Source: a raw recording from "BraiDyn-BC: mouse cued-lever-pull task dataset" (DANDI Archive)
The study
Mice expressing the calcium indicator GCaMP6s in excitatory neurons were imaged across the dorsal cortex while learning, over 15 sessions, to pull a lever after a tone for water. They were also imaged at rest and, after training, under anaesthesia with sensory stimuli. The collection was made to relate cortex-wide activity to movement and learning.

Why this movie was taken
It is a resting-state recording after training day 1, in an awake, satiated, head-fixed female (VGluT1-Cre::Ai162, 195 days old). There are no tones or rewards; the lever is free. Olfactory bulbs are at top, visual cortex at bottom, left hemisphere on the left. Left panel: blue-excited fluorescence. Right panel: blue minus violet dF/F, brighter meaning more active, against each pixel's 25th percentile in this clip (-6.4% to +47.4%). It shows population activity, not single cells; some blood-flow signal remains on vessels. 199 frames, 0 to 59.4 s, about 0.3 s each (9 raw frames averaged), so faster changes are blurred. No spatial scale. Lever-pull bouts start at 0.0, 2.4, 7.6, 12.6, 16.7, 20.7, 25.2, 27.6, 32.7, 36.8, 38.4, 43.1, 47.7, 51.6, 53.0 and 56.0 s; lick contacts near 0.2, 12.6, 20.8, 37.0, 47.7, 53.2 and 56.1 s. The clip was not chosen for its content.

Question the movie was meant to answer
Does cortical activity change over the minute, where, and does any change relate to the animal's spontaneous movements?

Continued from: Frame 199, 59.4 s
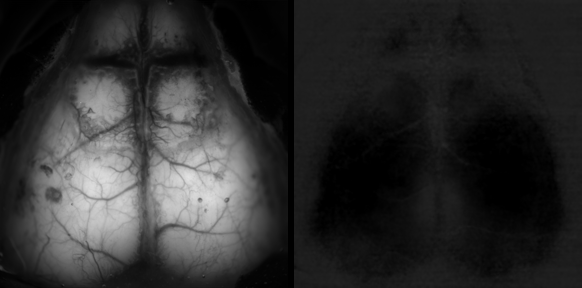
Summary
In this awake, resting mouse, excitatory neurons across dorsal cortex fire in shifting regional patterns, closely matched between the hemispheres. Callosal and shared thalamic inputs, known from other work, probably provide that symmetry. Anterolateral frontal and lateral, probably orofacial, cortex fires in nine brief bursts of about 30 to 47% above baseline (12.6, 25.2, 27.6, 31.2, 32.7, 40.2, 43.2, 51.6 and 57.9 s). After the six that accompany lever bouts, limb somatosensory activity outlasts frontal activity or falls more slowly (28.2, 33.3, 43.8, 52.5 s). Visual cortex and the olfactory bulbs often rise about a second after a bout begins.

Between bursts the cortex passes through other states: sustained limb and bulb activity during long pulls (2.4 to 6.2 s), a retrosplenial pattern in stillness (46.2 s), and strong visual activity without body movement (55.2 s). The bursts at 31.2, 40.2 and 57.9 s lack a limb phase. Blood inflow probably hastens some frontal falls and deepens the dips that follow, but the burst peaks are equally large without the blood correction.

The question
Activity clearly changes over the minute, and where is clear: compare the distributed pattern at 0.0 s, the frontal-orofacial burst at 40.2 s, visual activity at 55.2 s and sensorimotor depression at 59.4 s.

The relation to movement differs by region. Limb and bulb activity follow the load sensor's body movement across 2 s bins (rank correlation about 0.8), and limb cortex averages 13% during pulls against 3% otherwise. The same relation appears in this mouse on training day 15 (limb 0.5, bulbs 0.7) and in another resting mouse (0.8). Frontal cortex does not track body movement, yet its rise at bout onset (mean peak 23%) exceeds that at time-shifted bouts (about 12%). Frontal bursts tend to be larger for the shortest bouts, and limb responses larger for the longest. The 2.4 and 7.6 s bouts bring almost no frontal rise, and three bursts have no new bout or lick. Without face or body video, preparation, feedback, face movement and arousal cannot be separated.

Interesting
Limb activity distinguishes pulls from other frontal events. At 0.6 s after the six bout-related bursts limb signal is still 8 to 15%, but near zero after the three others. Confidence is moderate, with few events. Paw tracking and passive lever movement would test it.

The frontal bursts may not all be ordinary motor activity. Large, brief, bilateral events strongest in anterolateral cortex, resembling interictal spikes, occur in some GCaMP6 transgenic lines (PMC5604087). Nothing here shows that these are such events, and their timing with brief pulls is compatible with commands, twitches or startle. Confidence is low; full-rate imaging, field potentials and face video would decide.

Visual cortex is often low just before a bout (20.7, 32.4, 36.6, 42.9, 51.3 s), often more on the right. The fall is clear in each case, its link to bouts is weak: it also occurs near 45 and 58.5 s. Pupil and eyelid video and recordings in darkness would help.

The olfactory bulbs rise about 0.9 s after bouts and with body movement, suggesting that sniffing accompanies movement; in rodents breathing, whisking and head movements are coordinated (PMC4887653). Nasal airflow recording would test it.

